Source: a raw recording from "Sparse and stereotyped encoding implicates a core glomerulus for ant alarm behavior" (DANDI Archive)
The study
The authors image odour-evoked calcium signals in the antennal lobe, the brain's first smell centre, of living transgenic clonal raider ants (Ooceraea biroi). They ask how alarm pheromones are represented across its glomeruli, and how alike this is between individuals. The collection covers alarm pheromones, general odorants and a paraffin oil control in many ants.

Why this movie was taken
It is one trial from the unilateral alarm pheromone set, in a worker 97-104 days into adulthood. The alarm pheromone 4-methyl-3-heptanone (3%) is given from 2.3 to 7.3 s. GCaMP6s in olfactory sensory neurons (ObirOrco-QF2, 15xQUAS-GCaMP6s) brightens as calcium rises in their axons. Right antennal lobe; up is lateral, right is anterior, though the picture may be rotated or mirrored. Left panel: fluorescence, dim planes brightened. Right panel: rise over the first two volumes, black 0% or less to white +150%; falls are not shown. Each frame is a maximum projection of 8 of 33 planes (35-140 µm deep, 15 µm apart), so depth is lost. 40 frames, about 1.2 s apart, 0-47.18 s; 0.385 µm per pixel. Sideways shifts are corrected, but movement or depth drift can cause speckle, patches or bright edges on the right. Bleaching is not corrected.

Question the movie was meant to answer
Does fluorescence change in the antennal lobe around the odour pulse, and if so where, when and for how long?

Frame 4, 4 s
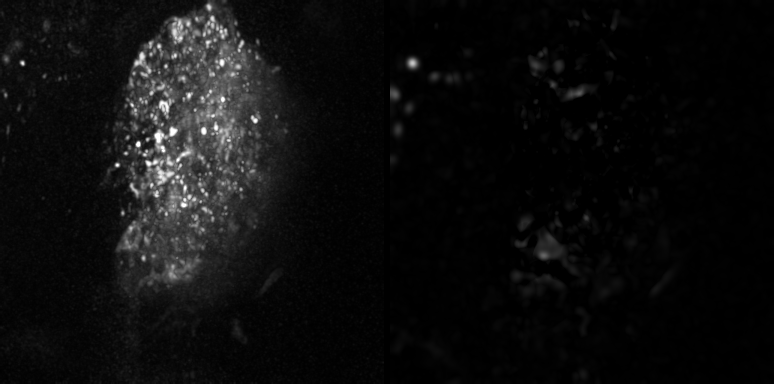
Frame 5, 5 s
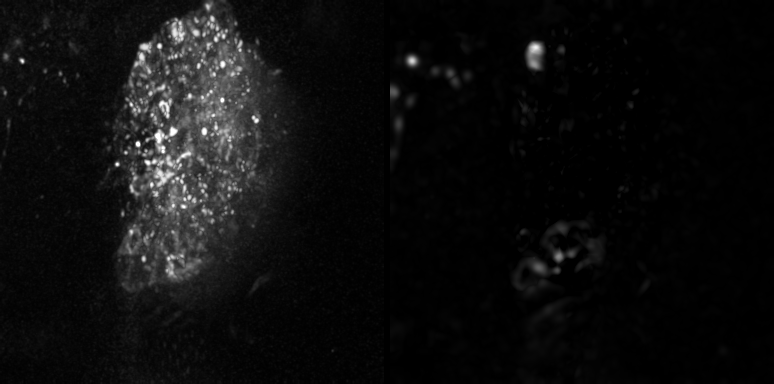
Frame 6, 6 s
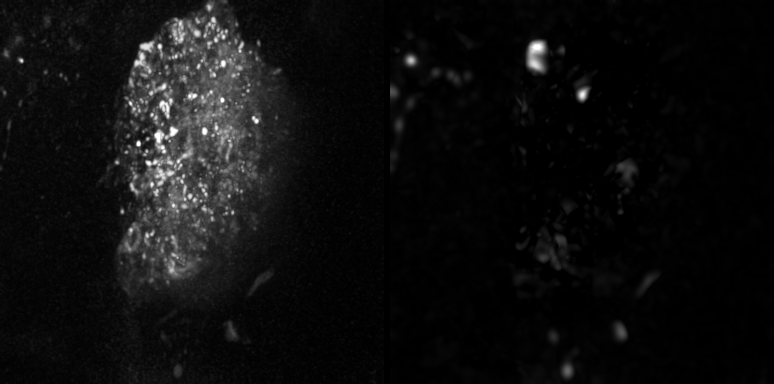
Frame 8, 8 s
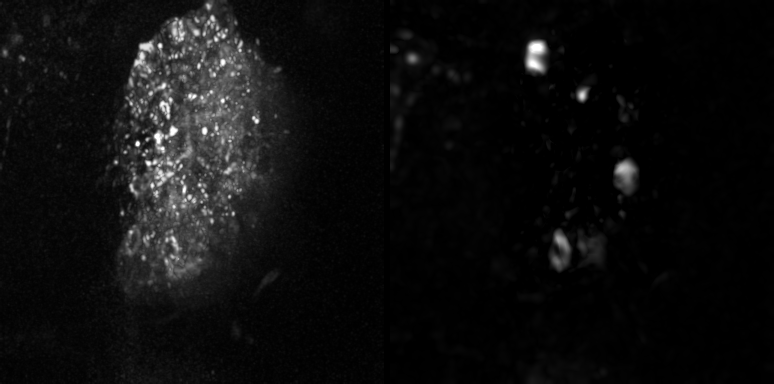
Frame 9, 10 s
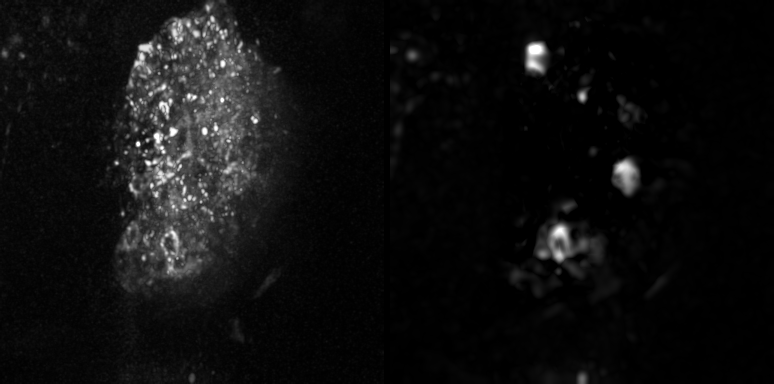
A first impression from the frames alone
Odour-timed calcium rise in beaded fibres outside the glomerular neuropil, the first signal of the trial and the first to end. The frames show two rows of beads brightening in the volume that starts about 1.3 s into the pulse. They hold their rise through most of the pulse, fade as it ends and are dark by about 15 s. The background describes sensor only in sensory axons converging on glomeruli, so a strong response outside the lobe is unexplained. According to the earlier notes, the fibres lit again in the same volume of a second trial in this ant. Inference: they could be a sensory axon tract, axons passing to another brain region, or non-sensory neurons in which the Orco driver is active. Their apparent lead over the glomeruli needs caution, because a volume takes about 1.2 s. If the fibres lie in late-scanned planes and the patch in early-scanned ones, much of a one-volume lead could come from scan order.

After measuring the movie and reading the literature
Beaded fibres outside smell centre flash at odour
In one ant, in both of two trials with the same alarm pheromone, a few beaded fibres outside the brain's first smell centre lit up together for a few seconds around the start of the odour; whether the odour itself caused this is untested.

The missing tests come first. No paraffin oil or no-odour movie, no unprojected planes and no expression map were available, so cause and cell type are untested.

What is seen: in one ant, in 2 of 2 trials with 4-methyl-3-heptanone, beaded fibres outside the lobe where smell axons end light up together. Two rows of beads, posterior-lateral to the lobe, are dark for three volumes and bright in the fourth. Six traced beads jump by 17-80 times their noise in one volume and share one time course, r at least 0.95, as expected of branches of one or a few cells. The repeat shows the same six beads in the same volume. The lobe moves 0.3 px or less, neighbouring spots stay put, and the beads show in raw fluorescence.

The reader's timing is partly right. The beads are near peak for three volumes and still at two thirds when the pulse ends, but they fall smoothly from inside the pulse with a time constant of 4.4 s. That matches beads already bright before the odour in this movie (4.1-6.5 s), suggesting a short burst. Such beads in other movies mostly fade faster (1.7-6.1 s), so firing for a few seconds is possible. Glomeruli stay high for much longer.

Generality is weak. A second subject given the same odour shows a fainter event, one volume late like its glomerulus, clear in one of two traced beads. A third shows none. No event appears with 6-methyl-5-hepten-2-one in another subject, or in the first ant with 4-methyl-3-heptanol, where imaging depth may differ. Odour specificity is not shown.

The maximum projection cannot create a synchronous rise in raw fluorescence, but it can create the apparent one-volume lead, since a stack takes 1.2 s, and it can hide fibres between planes. A posterior-lobe patch at frame 3 also precedes the beads.

I infer central neurons carrying the sensor outside the intended cells. They are varicose, and similar neighbours are active without the odour. Marker promoters can cause such label in mosquito orco-QF2 lines; this line's ie1-DsRed marker is untested. Sensory axons remain a strong rival, as does a response to valve or airflow.

The source paper could not be opened. The nearest paper opened, PMC11265976, uses frames 1-5 as baseline and 9-14 as peak in glomerulus-sized regions, so it would tend to miss this. What is left as new is the repeated event outside the lobe in one ant.

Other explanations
1. Sensory axons of Orco neurons outside the glomeruli (tract or stray branch), about 35-40%. For: the line is designed to label these. Against: time course unlike the glomeruli measured; neighbours active without the odour. A briefly responding receptor type could do it.
2. Valve, airflow, arousal or animal movement rather than the odour, about 30% (cause, so it overlaps with either cell type). For: onset precedes the strong glomerular rise; no paraffin movie; beads decaying from frame 1 in several recordings show that non-odour events drive similar fibres. Against: the same valve sequence gave nothing in this ant's heptanol trial (weak, depth); the weaker subject's beads shift with its glomerulus (one case).
3. Chance spontaneous burst, under 5%: 6 of 6 beads in the same volume in both trials of this ant; but for the single weaker subject chance is a live possibility.
4. Tissue movement bringing static beads into a plane, under 3%: lobe shift 0.3 px or less, static neighbours, smooth decay, exact repeat. Depth movement could not be measured directly.
5. dF/F or projection artefact, under 2% for the brightening: it is in the raw panel, and a maximum projection cannot create a synchronous rise. Projection CAN create the apparent one-volume lead, the apparent 'rows' (beads from different depths) and false absences.
6. Heptanone specificity: not shown. In the heptanol trial one landmark ring is brighter (about 85 against 48, a check, contrast set per movie), so depth may have shifted; planes are 15 um apart.

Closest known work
Nearest opened: PMC11265976 (passages and opening read): same line, odours and method; lobe glomeruli only, no extra-lobe response in the passages read. New beyond it: the timed event in fibres outside the lobe. PMC11917485 (passages read): mosquito orco-QF2 with 15xQUAS-mCD8::GFP showed spurious central-brain fluorescence, removed by excising the 3xP3 marker; same kind of expression caveat, other species and marker, anatomy not activity. PMC13733831 (abstract only): spontaneous calcium events in developing ant sensory neurons; pupae. PMC8323255 (passages read): beetle palp sensory neurons project outside the antennal lobes, to gnathal centres; other place and species. PMC5063964 (abstract only): mosquito Orco axons from the labella reach the suboesophageal zone; anatomy. PMC6851382 and PMC8154038 (abstracts only): odour or pheromone neurons in moth lateral protocerebrum; other method and cells. None that I read reports alarm-pheromone-timed activity in fibres outside the lobe of an Orco-driven line.

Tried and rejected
Sideways motion and dF/F display artefact: rejected for the brightening. 'Ends with the pulse': replaced by a smooth decay that starts during it. 'Indistinguishable from indicator clearance': softened, because beads in other movies decay faster. Searching offsets for the same beads in the heptanol trial: largest mean rise 1.3 grey levels, most offsets negative. Beads already bright at frame 1 were counted outside the lobe: 17 main, 9 repeat, 25 heptanol, 13 rec_16000614, 0 and 0 in the other two; I did not check each spot by eye. Weaker subject: single-bead tau 2.5 and 5.4 s, one bead sits among already bright ones. Depth and plane times cannot be recovered.

